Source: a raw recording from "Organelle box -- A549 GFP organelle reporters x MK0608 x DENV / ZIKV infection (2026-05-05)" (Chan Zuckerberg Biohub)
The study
Live A549 human lung adenocarcinoma cells carrying one GFP organelle marker and one mCherry virus reporter are imaged in 3D, with or without dengue or Zika virus, in the antiviral MK-0608 (blocks viral genome replication) or DMSO.

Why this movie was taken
It is one field of well G3, uninfected with 30 µM MK-0608, a drug-only condition to set beside uninfected and Zika-infected wells in DMSO. Nobody chose it for its content. Top left: GFP-G3BP1, a stress granule marker, as a maximum projection that may not span the cells' whole depth. Top right: label-free phase, one plane. Bottom left: mCherry pAL17, a Zika translocation sensor; sensors of this kind are generally anchored in the endoplasmic reticulum and enter the nucleus once cut by viral protease. Bottom right: merge, GFP green, mCherry magenta. Spinning-disk confocal, 0.353 µm per pixel, fixed contrast, gamma 0.7; bright parts can saturate. Only 4 frames, at 0, 6, 12 and 18 h after the first, so cells can move, divide or detach unseen. Bleaching, drift and focus are uncorrected. Fields of one well may overlap and are not independent replicates.

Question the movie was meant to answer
In uninfected cells given MK-0608, how do G3BP1 and the Zika sensor appear, and do they or the cells change over 18 h?

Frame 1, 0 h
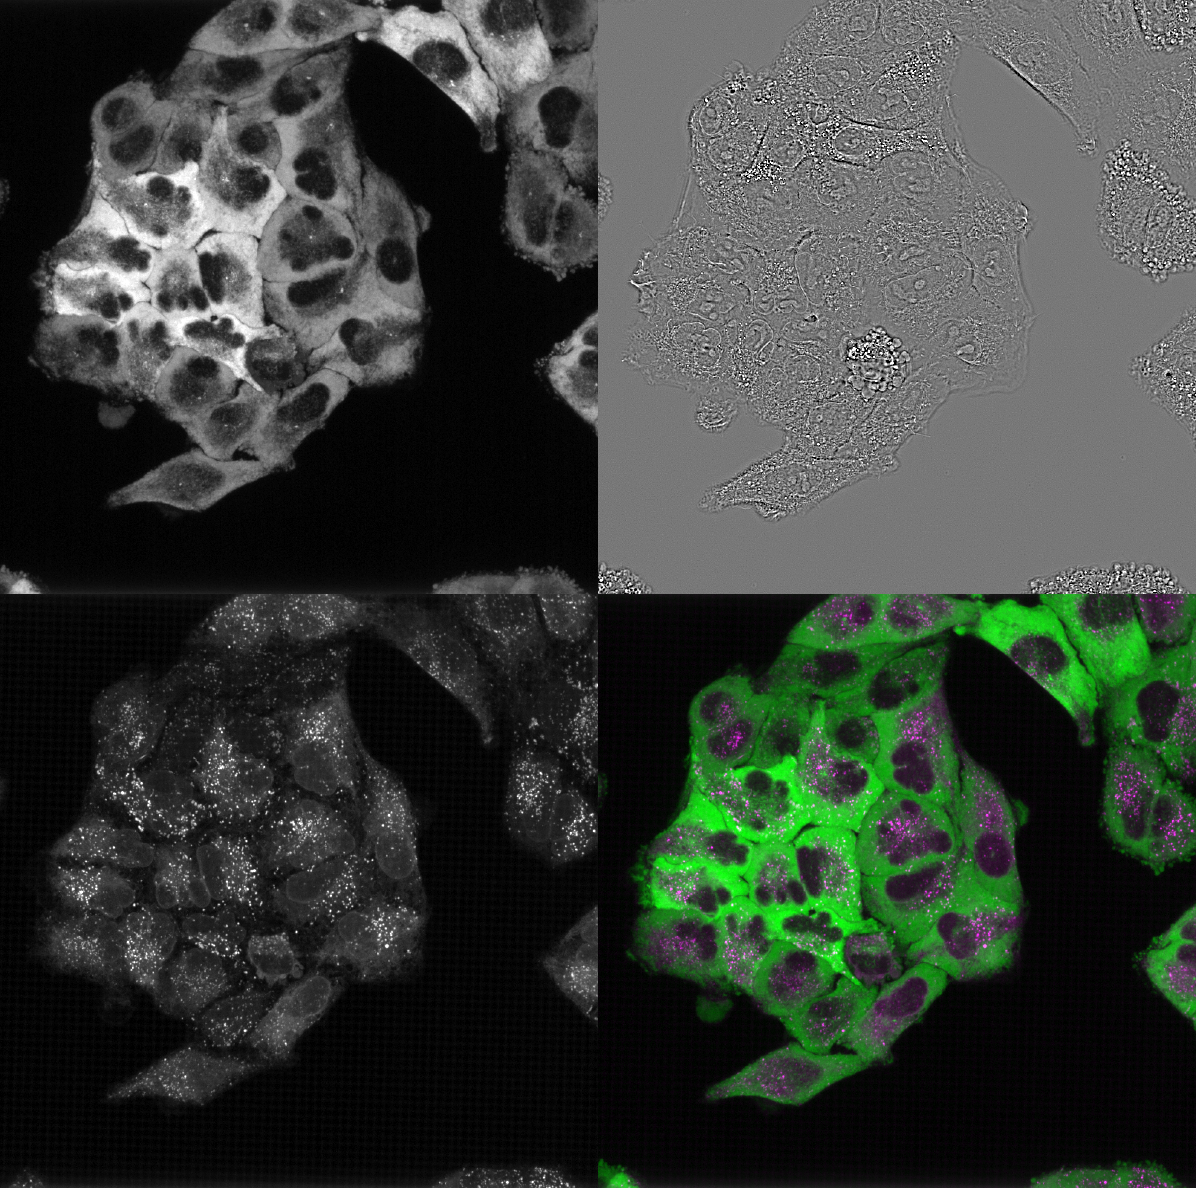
These A549 cells grow as a cohesive epithelial island, and two reporters probe how they would meet a flavivirus. G3BP1 is an RNA-binding protein that normally stays dispersed in the cytosol; when stress stalls translation and releases mRNA from ribosomes, it condenses with that RNA into stress granules. The Zika sensor should remain tethered to ER until viral protease cuts it and frees mCherry to enter nuclei. MK-0608 is a nucleoside analogue aimed at the viral polymerase, so with no virus present this well tests whether the drug itself disturbs either reporter or the cells.

At this point G3BP1 is mostly diffuse and leaves the nuclei dark, with only sparse fine specks, so there is no widespread stress granule response. Its level differs strongly between neighbours, probably through unequal transgene expression. The sensor appears uncut: most nuclei are no brighter than the nearby cytoplasm, a few carry a faint even signal, and some have a thin rim consistent with ER-continuous nuclear envelope. Its many juxtanuclear puncta rarely coincide with G3BP1 specks and may be sensor aggregates or lysosomes holding acid-resistant mCherry.

Many nuclei are already lobed or fragmented-looking, mostly among the high-G3BP1 cells. Lobed nuclei also occur in DMSO wells at this time, so the drug is not needed to make them. One cell inside the island is covered in blebs. The sensor appears to outline an oval nucleus in it, which argues against mitosis; spread cells at other free edges carry similar beads, so blebbing alone does not mean death.

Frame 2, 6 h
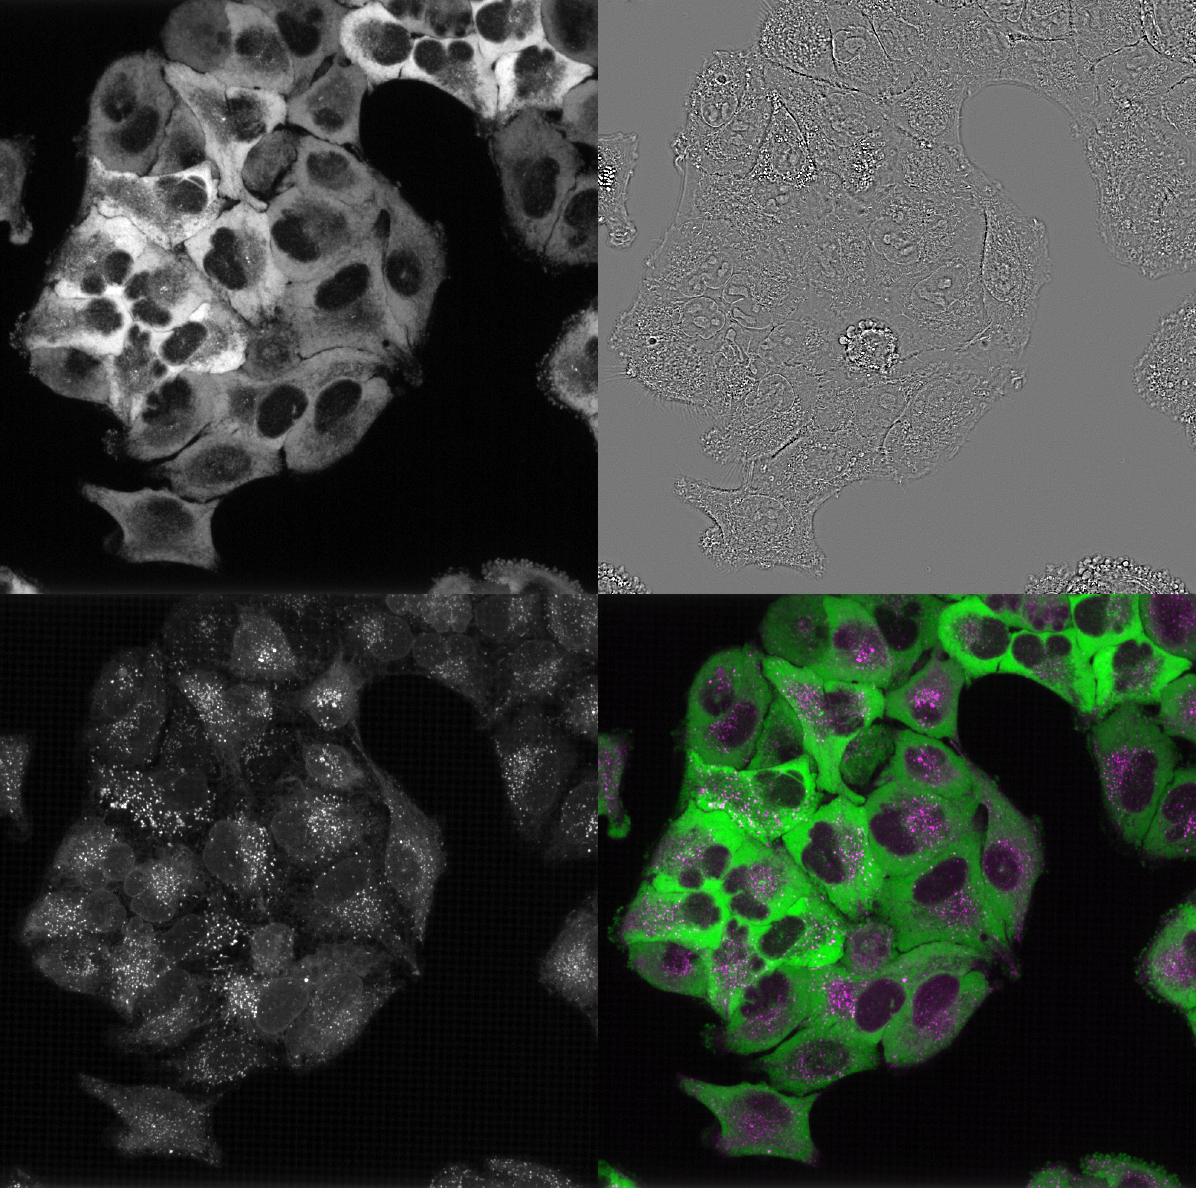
The cells stay alive and motile under the drug, rearranging within the cohesive island while neither reporter switches state. Cells have crowded into the bridge to the neighbouring group, whose free edge is now a smooth concave arc, as expected of cells pulling on one another through junctions. The cell at the island's tail has spread into several protrusions and pulled most of its edge away from its neighbour, although phase still shows thin fibres and a narrow seam between them. Its contact is therefore loosened rather than clearly lost. Division could contribute to the rearrangement, but six-hour gaps hide it.

G3BP1 remains diffuse, with no new granules, so there is still no sign of widespread stress granule assembly. The sensor keeps its juxtanuclear puncta, coarser in a few cells. Some nuclei still carry a faint, even sensor signal that can match or slightly exceed nearby cytoplasm; the balance between nuclei and cytoplasm has not moved since the start, so this is probably baseline rather than cleavage.

The blebbed cell appears to be still there, rounder and more compact, about 20 µm across. Because it seemed to have an oval nucleus at 0 h, a mitotic arrest lasting the whole interval is unlikely. Its nucleus cannot be resolved now, so it may be a contracted, blebbing cell or a dying one. Lobed nuclei persist elsewhere.

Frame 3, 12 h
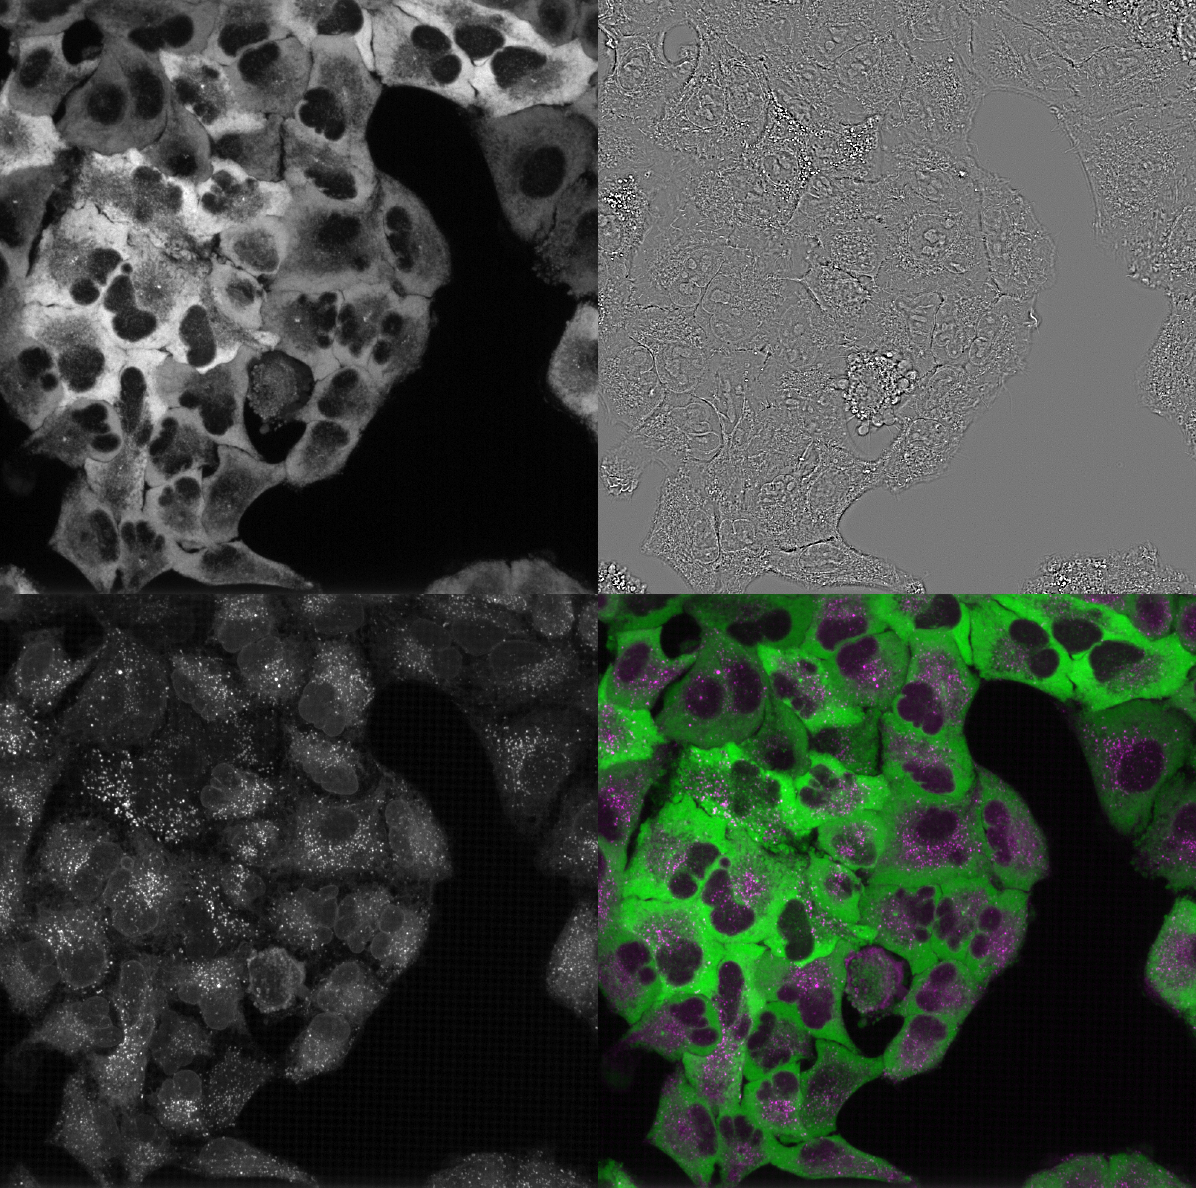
The island expands and closes gaps while both reporters stay uncut and undispersed from their baseline sites. Cells now cover about 73% of the field, up from about 58% at 6 h, and bridge to the cells on the left and to the group at the tail. Because the covered area and the number of nuclei rise together, packing is only slightly tighter, and cells arriving from outside the field must contribute. Division probably contributes too: two small, compact cells now lie side by side in the middle of the island and could be recent daughters, though no mitosis was caught.

Nuclear shape changes mainly by region. Multilobed or fragmented-looking nuclei, earlier concentrated among the high-G3BP1 cells, are now common on the right and lower sides, where most were smooth ovals at 6 h; across the whole field the rise is modest. Two adjacent cells on the right both carry them, as daughters of a faulty division might, with chromosomes re-enclosed in separate lobes.

G3BP1 is still cytosolic with only scattered specks. The sensor shows no uniform nuclear gain that would suggest cleavage, but its brightest puncta are dimmer than at 6 h while its diffuse signal holds steady.

A heavily blebbing cell, probably the earlier one, has widened to about 27 µm beside a small gap. It has a flattened skirt low in G3BP1, and the sensor rings a rounded centre that is probably its nucleus, so it may be respreading rather than dying.

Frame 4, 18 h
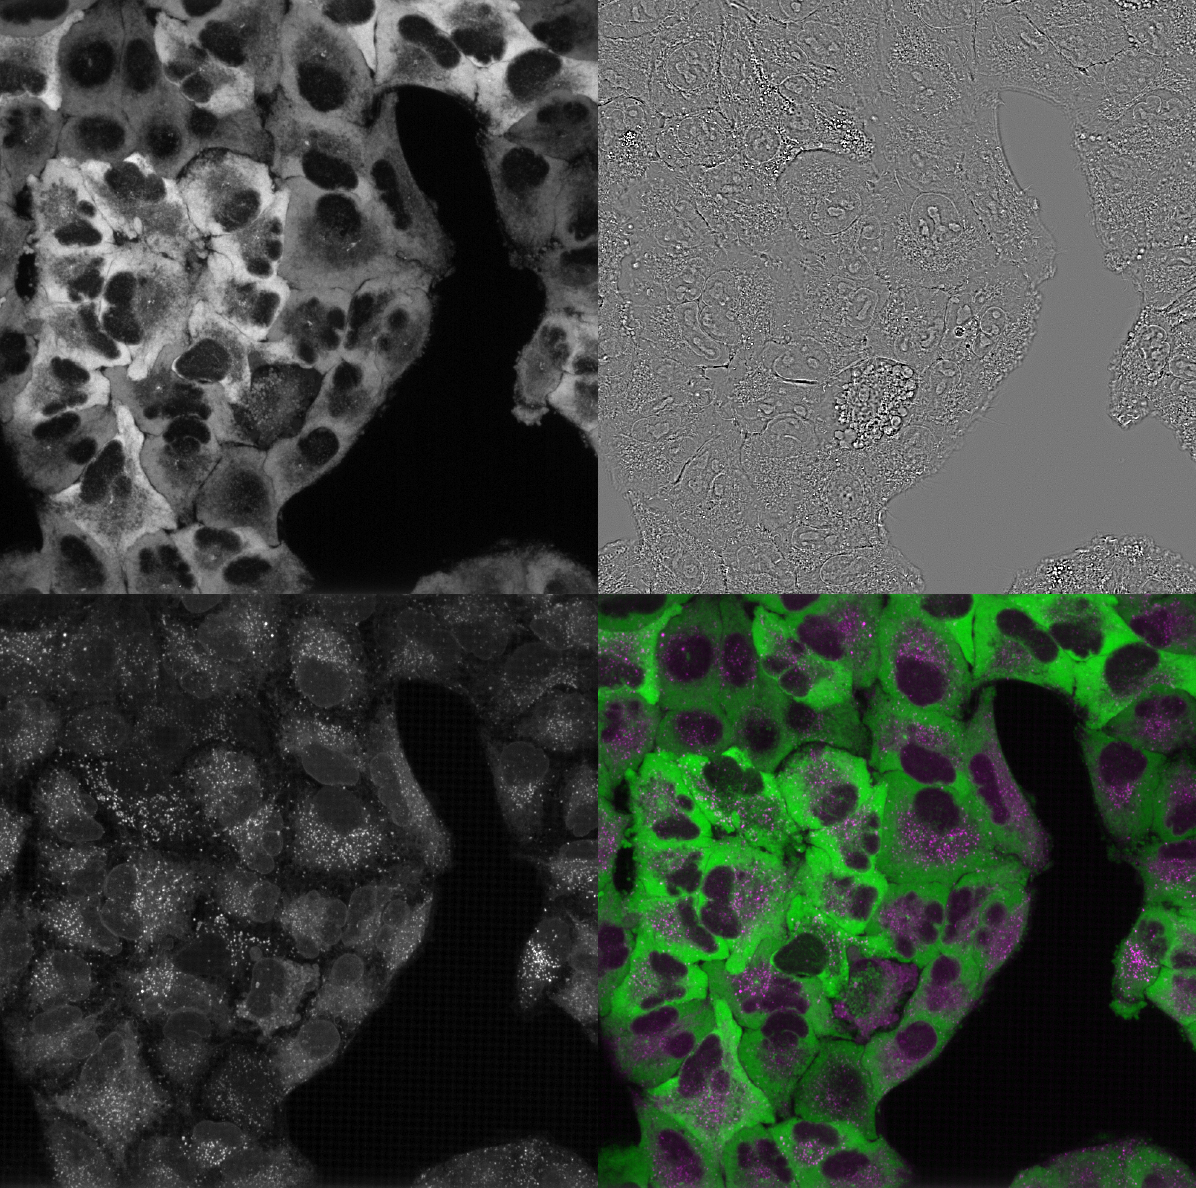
The epithelium keeps closing its gaps, now covering about 79% of the field. Cells have filled the hole beside the blebbed cell and joined into a broader sheet at the island's tail. The cleft on the right narrows from about 25–29 µm to 19 µm at its middle, the island's edge moving in above and the facing group's edge advancing below. This coordinated spreading argues against general drug toxicity over 18 h, and DMSO fields fill in to a similar extent.

The multilobed nuclei look like a stable state: the adjacent pair on the right keeps them, in spread cells with intact, G3BP1-filled cytoplasm. Apoptotic fragmentation would probably have ended in shrinkage by now, so a faulty mitotic exit or strained nuclear envelope fits better. DMSO wells show the same nuclei and a similar rise, so they are probably a property of these cells or of the imaging rather than of MK-0608.

The blebbed cell remains, still vesicular and low in G3BP1, but has spread to about 30 µm and is angular and wedged among its neighbours. The sensor outlines a smooth oval nucleus with reticular cytoplasm beside it, so it is more likely a living, respread cell than a corpse, although it may be damaged.

G3BP1 stays diffuse with sparse specks. The sensor makes no general nuclear gain, and its puncta persist but go on dimming while the diffuse signal holds, so neither reporter has visibly switched.

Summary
These A549 cells form a cohesive, motile epithelium carrying two dormant detectors. G3BP1 stays cytosolic until stress releases mRNA from ribosomes and it condenses with that RNA. The sensor stays anchored, probably in ER, until viral protease cuts it. MK-0608 has no viral polymerase to act on here.

At 0 h the cells form an island with open space around it, G3BP1 is diffuse with sparse specks, and the sensor sits in juxtanuclear puncta with weak reticular, rim or nuclear signal. By 6 h cells have crowded the bridge to the neighbouring group and the tail cell has loosened its contact. By 12 h the island has expanded and joined cells on its left and tail, through migration and probably unseen division. Multilobed nuclei, present from the start, spread to the right and lower sides at 12 h and persist at 18 h. By 18 h the cells have filled an internal gap and narrowed the cleft; cover has risen from about 51 to 79% of the field. One blebbed cell, apparently the same throughout, contracts by 6 h, then respreads with a visible nucleus.

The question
Neither reporter switches in any of the four frames. G3BP1 remains diffuse, excluded from nuclei and very uneven between cells, and bright specks do not increase (115 at 0 h, 99 at 18 h). In the Zika field checked they rise from 109 to 478. The sensor's median nucleus-to-cytoplasm ratio stays near 0.9, against a rise from 0.9 to about 4.5 with Zika. One reporter feature does change: the brightest sensor puncta lose about a third of their contrast while diffuse sensor holds steady. DMSO fields show the same or more, so this is not specific to the drug.

The cells rearrange, spread and close gaps, as in DMSO. Irregular nuclear outlines rise from roughly 3 in 10 to 4 in 10; the two DMSO fields rise from about 2 in 10 to 3–4 in 10. The outline measure merges some touching nuclei and gaps, so these are estimates. One drug well and one DMSO well give no sign of a large drug effect but cannot exclude a small one, and six-hour gaps would miss transient granules. Fine specks could be small granules or another structure.

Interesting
1. Multilobed nuclei occur in spread, apparently viable cells, and an adjacent pair on the right keeps them from 12 to 18 h. They also occur in DMSO, which favours faulty chromosome segregation, a strained envelope or this line's background over a drug effect. I am confident of the shapes, not the cause. Test: count them blind across wells, with a histone marker, lamin staining and five-minute imaging.

2. Sensor puncta may be lysosomal mCherry rather than intact sensor. Some cells with little diffuse sensor, including one at 18 h with a notably dark nucleus, lie among coarse puncta. In Zika-infected cells puncta remain beside nuclei already filled with freed mCherry, so at least some are out of the protease's reach. mCherry is known to stay fluorescent in lysosomes (PMC3931630). Dimming while diffuse signal holds could be turnover or dilution by growth; uniform bleaching would need new synthesis to hide it, and focus changes are not excluded. Confidence is moderate. Test: add LAMP1 and ER markers and image parental cells.

3. Cells with high G3BP1 stay grouped within the island throughout, suggesting related cells that inherit expression level. Confidence is moderate for the grouping and low for ancestry. Because overexpressed G3BP1 alone can drive granule assembly (PMC13036192), this could bias responses. Test: track lineages and apply arsenite, scoring granules against G3BP1 level.

